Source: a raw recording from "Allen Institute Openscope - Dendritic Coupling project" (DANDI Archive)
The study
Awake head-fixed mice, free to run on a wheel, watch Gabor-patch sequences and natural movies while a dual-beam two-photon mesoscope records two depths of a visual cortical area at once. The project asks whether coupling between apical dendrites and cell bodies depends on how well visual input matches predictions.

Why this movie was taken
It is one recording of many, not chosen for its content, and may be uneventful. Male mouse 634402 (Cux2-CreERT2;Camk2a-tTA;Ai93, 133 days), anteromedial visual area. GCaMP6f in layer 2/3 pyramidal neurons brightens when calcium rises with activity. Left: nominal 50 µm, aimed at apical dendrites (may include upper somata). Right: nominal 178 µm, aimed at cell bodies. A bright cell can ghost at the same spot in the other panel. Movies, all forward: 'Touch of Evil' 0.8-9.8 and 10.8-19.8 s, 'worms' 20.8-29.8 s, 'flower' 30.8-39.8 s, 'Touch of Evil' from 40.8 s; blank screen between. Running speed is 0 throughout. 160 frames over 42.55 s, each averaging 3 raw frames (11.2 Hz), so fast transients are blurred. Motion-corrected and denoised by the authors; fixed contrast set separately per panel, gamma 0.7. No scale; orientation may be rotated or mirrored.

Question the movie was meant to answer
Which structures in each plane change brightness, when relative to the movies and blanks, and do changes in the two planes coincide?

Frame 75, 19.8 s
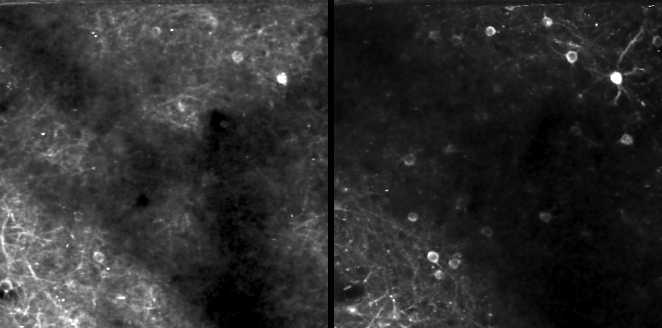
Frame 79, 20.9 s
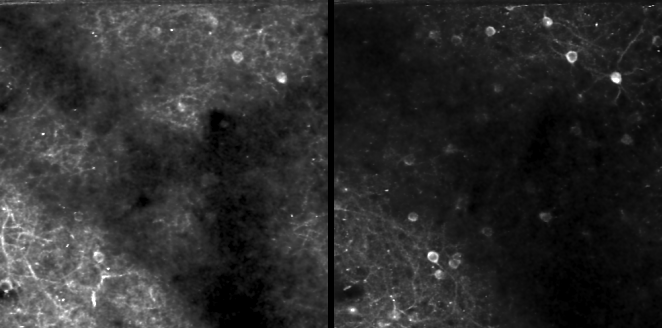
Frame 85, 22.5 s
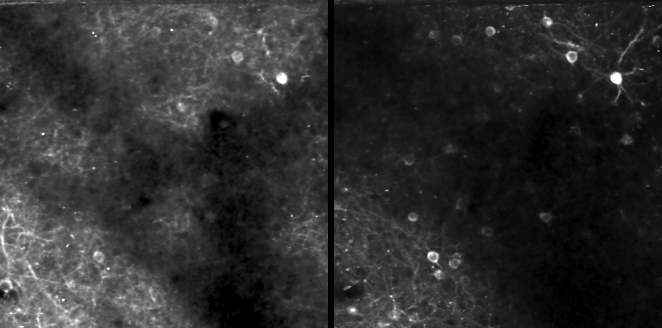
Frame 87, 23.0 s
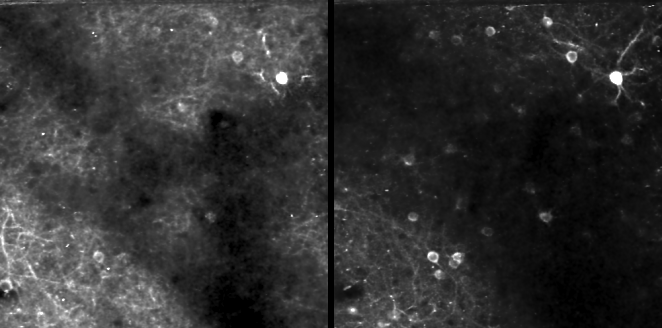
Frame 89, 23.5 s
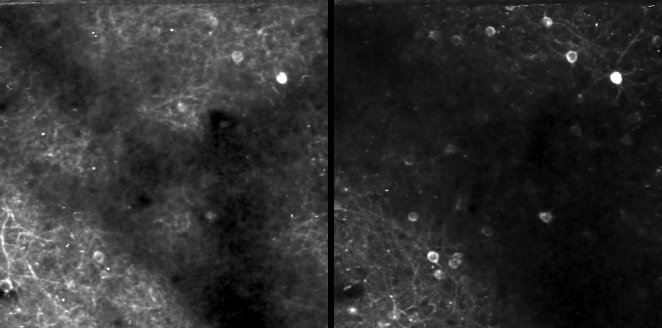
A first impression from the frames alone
Bursts come in pairs about 2.5 s apart, and only the second of each pair lights the shallow stretches. Seen: the soma rises at 19.8 then 22.5 s, 30.0 then 32.4 s, and weakly at about 39.7 then 42.3 s. The shallow stretches brighten strongly with all three second events and hardly at all with the three first events, although the deep branches at 19.8 s were as bright as at 22.5 s. Established: back-propagation into apical branches varies with inhibition, dendritic state and coincident input. Inference: the second burst may meet a primed or disinhibited apical tree, or may coincide with movie-driven apical input absent in the blank. Order, burst strength and stimulus state (blank versus movie) are confounded, saturation hides true burst size, and no path proves that the stretches belong to this cell.

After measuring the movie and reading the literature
Stronger bursts, not second bursts, light upper branches
A mouse visual-cortex neuron fired three pairs of bursts, and thin processes imaged above it lit up brightly only in the two strongest of its six bursts; four comparison cells gave no sign that being second in a pair adds anything beyond burst strength, although this one cell cannot separate the two.

What cannot be settled comes first. In this neuron the strong bursts are also second bursts and fall during movies; the clip is clipped in brightness and averaged three frames at a time; no z-stack traces the shallow stretches to the cell.

One layer 2/3 neuron gives six calcium events, in three pairs about 2.5 s apart. Around its ghost in the shallow plane, thin stretches brighten vividly in two of three second events and in none of three first events. The third second event shows a low response but is cut off by the clip's end.

The deep branches, almost unclipped, rise by 301, 615, 120, 598, 36 and 439 units; the stretches by 45, 283, 28, 365, 24 and 86. The two bursts that light the stretches are simply the two strongest. The first reader's equality of deep branches at 19.8 and 22.5 s compares a peak with a rising phase. One steep amplitude curve roughly describes the six peaks, but after the fact. Against this, frame 85 outshines frame 75 at similar branch brightness, and leave-one-out predictions miss by factors of about 1.4 to 3.5 among the larger events, over for the 19.8 s first burst and over for two of three second bursts. Denoiser leakage, frame averaging or real variability could explain that.

Four cells in three other movies separate order from strength better. With stretches chosen from one strong event, five of five strong bursts without a burst in the preceding 4 s of the clip light them, though one lies 1.6 s into its clip. Three of three weak followers do not. Across 30 non-independent held-out measurements, stretch brightness follows branch strength (Spearman 0.78) and followers show no excess. One cell is nearly proportional, so the steepness is not general, and one follower exceeds proportionality with one of two masks.

The pairing may come from the stimulus: first events at movie end, second about 1.6 s into the next movie. It rests on three cycles, and the cell ignores the first movie end.

Amplitude-dependent loss of signal towards distal dendrites is known. The nearest paper opened is PMC6974354, in V1 layer 5; PMC8979587 shows bursts recruiting layer 2/3 branches in slices. The record reports no result and no source paper was found.

Verdict: the brightness pattern is seen in two of three pairs; the order effect is unsupported, and strength is the likelier reason. Mechanism and parentage are untested.

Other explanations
1. Apical tree primed or disinhibited by the first burst: about 8%. For: frames 75 versus 85; low 19.8 s response. Against: the 42.3 s follower has a low ratio; strong non-followers light stretches in 3 comparison cells.
2. Stimulus state (blank versus movie): about 15% as a contributor. For: first events fall 0.0-0.2 s after movie end, second events 2.5-2.7 s after, i.e. about 1.5-1.7 s into the next movie. Against: the third second event, during a movie, has a low ratio. No main-cell event at the 9.8 s offset or after the 0.8 and 10.8 s onsets. Not separable from strength here.
3. Processing (denoiser leakage, 3-frame averaging, crosstalk handling): about 30% as contributor to the frame 75/85 residual. It cannot readily make the off-ghost stretches, which have no counterpart at the same spot in the deep plane.
4. Stretches belong to another co-active neuron: about 10-15%. They surround this soma and match its strongest events; no path traced.
5. Axial movement: unlikely, not directly measured. Lateral shifts below 0.2 px; neighbouring structure correlates 0.945-0.963 in all event frames checked.

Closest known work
Nearest opened: PMC6974354 (by keyword), V1 L5 soma, trunk and tuft in awake mice. Same: smaller proximal transients are more likely lost in distal dendrites; high-frequency bursts or tuft depolarisation give coupled events; visual stimulation did not change coupling. Differs: L5, V1, mainly GCaMP6s, identified neurons.
PMC8979587 (opened by keyword): L2/3 slices. Same: most branches with little calcium for one back-propagated spike respond to five at 150 Hz. Differs: in vitro.
PMC6821494 (opened by keyword): L2/3 and L5 motor cortex in vivo. Same: most dendritic transients coincide with global events. Differs: task, area, reconstructed dendrites.
PMC10860604 (opened by keyword): predecessor OpenScope study, unpaired compartments.
PMC10192216 (abstract only): predecessor data set.
Waters et al. 2003, supralinear Ca influx into L2/3 tufts, seen only as a reference in PMC8979587; Larkum et al. 2007 seen only as a citation: neither read.
Left as new: nothing general; an L2/3 example in area AM with unproven parentage.

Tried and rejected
Soma core as burst size: clipped, replaced by deep branches and soma edge. A check's masks were chosen by correlation with the soma, which favours strength-following pixels; a check replaced them with masks from one strong event and is the basis for counts here. In a check some small events did not track strength: 15985511 (614,300) gave stretch 36-37 at branch 3-33 (25.8, 38.1 s) but 13 at branch 125 (7.9 s, on another burst's decay); 15984092 gave 25 at branch 4 (46.1 s). Lower-left main neuron (454,262): dropped; after ghost exclusion only a 16-px distant patch remained, and it gave 56 and 20 for equally strong bursts (edge 329, 326). Integrated instead of peak size: 22.5 and 32.4 s still exceed 19.8 and 30.0 s (0.53, 0.63 versus 0.24, 0.29), third pair 0.51 and 0.20. Timing: three pair onsets at the 10 s stimulus cycle, p about 0.001, post hoc and blind to silence in the first 18 s, so only a lead.

